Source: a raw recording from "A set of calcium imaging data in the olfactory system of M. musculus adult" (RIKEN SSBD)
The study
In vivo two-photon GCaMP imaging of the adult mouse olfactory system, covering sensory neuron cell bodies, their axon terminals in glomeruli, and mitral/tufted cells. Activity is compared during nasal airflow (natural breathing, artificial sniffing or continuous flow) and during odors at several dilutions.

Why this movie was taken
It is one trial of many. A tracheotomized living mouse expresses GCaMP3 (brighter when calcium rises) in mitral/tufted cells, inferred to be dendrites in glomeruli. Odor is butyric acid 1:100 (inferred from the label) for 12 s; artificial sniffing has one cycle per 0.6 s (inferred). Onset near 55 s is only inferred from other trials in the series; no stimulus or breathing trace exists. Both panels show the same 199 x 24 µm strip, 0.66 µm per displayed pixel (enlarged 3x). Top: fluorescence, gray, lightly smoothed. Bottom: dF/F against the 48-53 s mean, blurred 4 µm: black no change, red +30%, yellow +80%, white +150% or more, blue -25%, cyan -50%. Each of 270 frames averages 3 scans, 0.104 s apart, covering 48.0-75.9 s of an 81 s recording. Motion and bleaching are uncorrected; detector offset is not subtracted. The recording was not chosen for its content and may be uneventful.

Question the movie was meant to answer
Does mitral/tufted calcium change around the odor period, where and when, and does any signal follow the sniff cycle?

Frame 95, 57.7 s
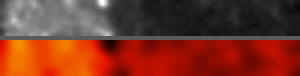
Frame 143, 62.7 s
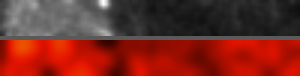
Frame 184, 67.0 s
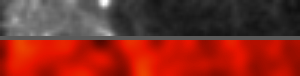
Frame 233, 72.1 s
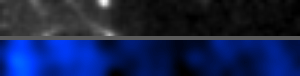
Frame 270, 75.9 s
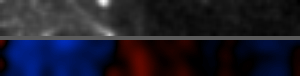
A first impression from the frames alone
After odor, the tufts lose tonic calcium signal and sniff ripple together, only in the neuropil. Seen: the neuropil goes from about 17-36% above its pre-odor mean at 67.0 s to about 20% below it by 68 s. It stays there for about 5 s with a ripple of about 2 points, whereas the pre-odor ripple was about 17 points with troughs near -9%. The neighbouring tissue keeps rippling at 0.6 s and is near or above baseline, so the boundary is sharp. Inference: the usual 'baseline' may contain airflow-driven calcium, and strong odor drive may temporarily remove it from this channel. Adapted sensory neurons would explain loss of level and ripple together without active inhibition. Interneuron inhibition that silences the tufts is the main alternative.

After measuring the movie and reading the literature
After odor, one glomerulus briefly stops following sniffs
In four of four repeats in one mouse brain field, when a 12-second smell ended, the output-cell branches in one odor-processing unit dimmed below their resting level and almost stopped pulsing with each sniff for several seconds while tissue next to it kept pulsing; why this happens was not tested.

The cause of this effect is untested: no movie offered here shows sensory axons, paused sniffing, blank trials or weaker odor. What follows separates what is seen from what is modelled.

Seen: in an artificially sniffing mouse, mitral/tufted dendrites in one glomerulus pulse once per 0.6 s even before odor. Butyric acid raises level and pulse size. When it ends, the dendrites overshoot the return to baseline: decoded dF/F falls to -21% and the pulse from 18 to about 2 points, well below pre-odor troughs at about -10%. This happens in 4 of 4 trials and in 16 of 16 neuropil tiles. Adjacent tissue keeps pulsing at nearly full size, so airflow continues. All trials come from one field, so the claim covers one glomerulus and one odor.

Against a strict reading: the far right of the strip also dips, later and more weakly, in 4 of 4 trials. 'Strongest and nearly complete in the neuropil' replaces 'only'. Soma and/or border dendrite also dim in three trials, so drift may add to the size; in trial 27 they are steady while the neuropil is 19-20% down. Averaging and blur are constant and cannot remove ripple only after odor.

Modelled: the fall after odor fits a decay of 0.30-0.37 s. At 0.30-0.35 s, pre-odor drive comes down to about or below the post-odor level between sniffs, so losing the sniff-driven pulses could by itself produce the undershoot. With a faster decay of 0.15-0.20 s, 10-39% of the drive persists between sniffs and a tonic part must also vanish. Points with larger ripple drop further, also after removing brightness (partial r 0.74-0.91). That supports the first reader's idea that the usual baseline contains airflow-driven calcium. But ripple recovers ahead of level in all four trials (narrowly in trial 30), and in trial 26 part of the drop is unrelated to ripple. So some additional suppression is likely.

Mechanism, inferred: adapted sensory neurons fit (prolonged odor is reported to reduce peripheral input, PMC4585128), but terminal inhibition, tuft inhibition or intrinsic adaptation fit about as well, and the lag in level favours a bulbar share.

Post-odor suppression of odor-activated glomeruli in mitral/tufted dendrites is already published (PMC13066794), as is clean-air sniff locking (PMC7378796). What remains is the almost complete loss of sniff ripple alongside it, which I did not find in the passages read. The probable source paper could not be opened and, by the file name, likely plots these trials. This is a robust observation, a new case of a known after-effect, with an open mechanism.

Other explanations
1. Postsynaptic inhibition or intrinsic after-hyperpolarisation of the tufts as main cause (about 35%). For: level lags ripple in 4 of 4 recoveries; a tonic part is also lost if indicator decay is 0.2 s or less; PMC13066794 argues sensory inhibition is unlikely to be the sole cause of OFF suppression. Against: with decay near 0.3 s no further drop is needed. Not separable here.
2. Presynaptic inhibition or depression of sensory terminals (about 20%). It would look the same as adaptation; terminals were not imaged.
3. Focus, motion or bleaching as the whole effect (about 3%). For: soma and/or border dendrite fall in 3 of 4 trials, so they can add to the size of the drop. Against: trial 27 is clean, timing is locked to odor end in 4 of 4, ripple fraction also falls, and the signal starts to recover.
4. Interrupted airflow (about 1%). Against: ripple continues outside.
5. Indicator floor (about 1% as sole cause): calcium below GCaMP3's sensitive range could hide some remaining ripple. It would still require a real fall in calcium and cannot be excluded as a contributor.

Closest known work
Nearest: PMC13066794 (opened). Two-photon GCaMP6f of mitral/tufted glomerular dendrites in mice; glomeruli active during odor are suppressed after it, for seconds. Same: structure, sign, timescale. Differs: in the passages read, no sniff-locked ripple is analysed or said to be lost. What is left as new is only the near-complete loss of sniff ripple together with level, at sub-sniff resolution, in one glomerulus.
PMC8059884 (opened): suppressive mitral/tufted calcium responses often come with glutamate below baseline, attributed possibly to adaptation or inhibition of sensory input. Differs: no post-odor sniff-ripple loss found in passages read.
PMC4585128 (opened): 30 s odor lowers later glomerular odor responses to 70% at 1 min; title attributes it to reduced peripheral input. Differs: tests odor responses, not clean-air sniff drive.
PMC7378796 (opened): baseline sniff locking in sensory terminals and tufted cells. Same: baseline ripple. Post-odor loss not seen in passages read.
PMC8474650 (opened): bulb output adapts more than input over repeated odors; counts against a purely peripheral account.
PMC3578271 (opened): OFF and inhibited juxtaglomerular cells; a possible source of inhibition.
PMC4672005 (opened): mitral/tufted adaptation to odor; nothing on this effect in passages read.

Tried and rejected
Focus/bleach: soma, border-dendrite and centroid checks; only trial 27 is clean. Repeated frames and clipping: none that matter.
Brightness as the cause of the drop-ripple correlation: rejected by partial correlation, 0.74-0.91.
Gray-panel -33% as dF/F: rejected, because the gray panel may have had its black level subtracted; decoded colour used instead.
Strict confinement to neuropil: rejected, weaker delayed dip at the right end in 4 of 4.
Level and ripple recovering in strict proportion: rejected.
Claim that no tonic signal is lost: withdrawn, since it depends on indicator decay.
Could the processing make it? Averaging 3 scans (9.6 Hz) and 4 um blur are constant through the movie and still show 18-point ripple before odor, so they cannot erase it only after odor. The 48-53 s reference sets the zero and, with the pedestal, the percentage, not the sign. The excerpt ends at 75.9 s and hides full recovery. Colour decoding has small errors (baseline reads -0.1 to -0.5%).
Source paper sought by title and authors: not retrieved. Search limit reached at a check.

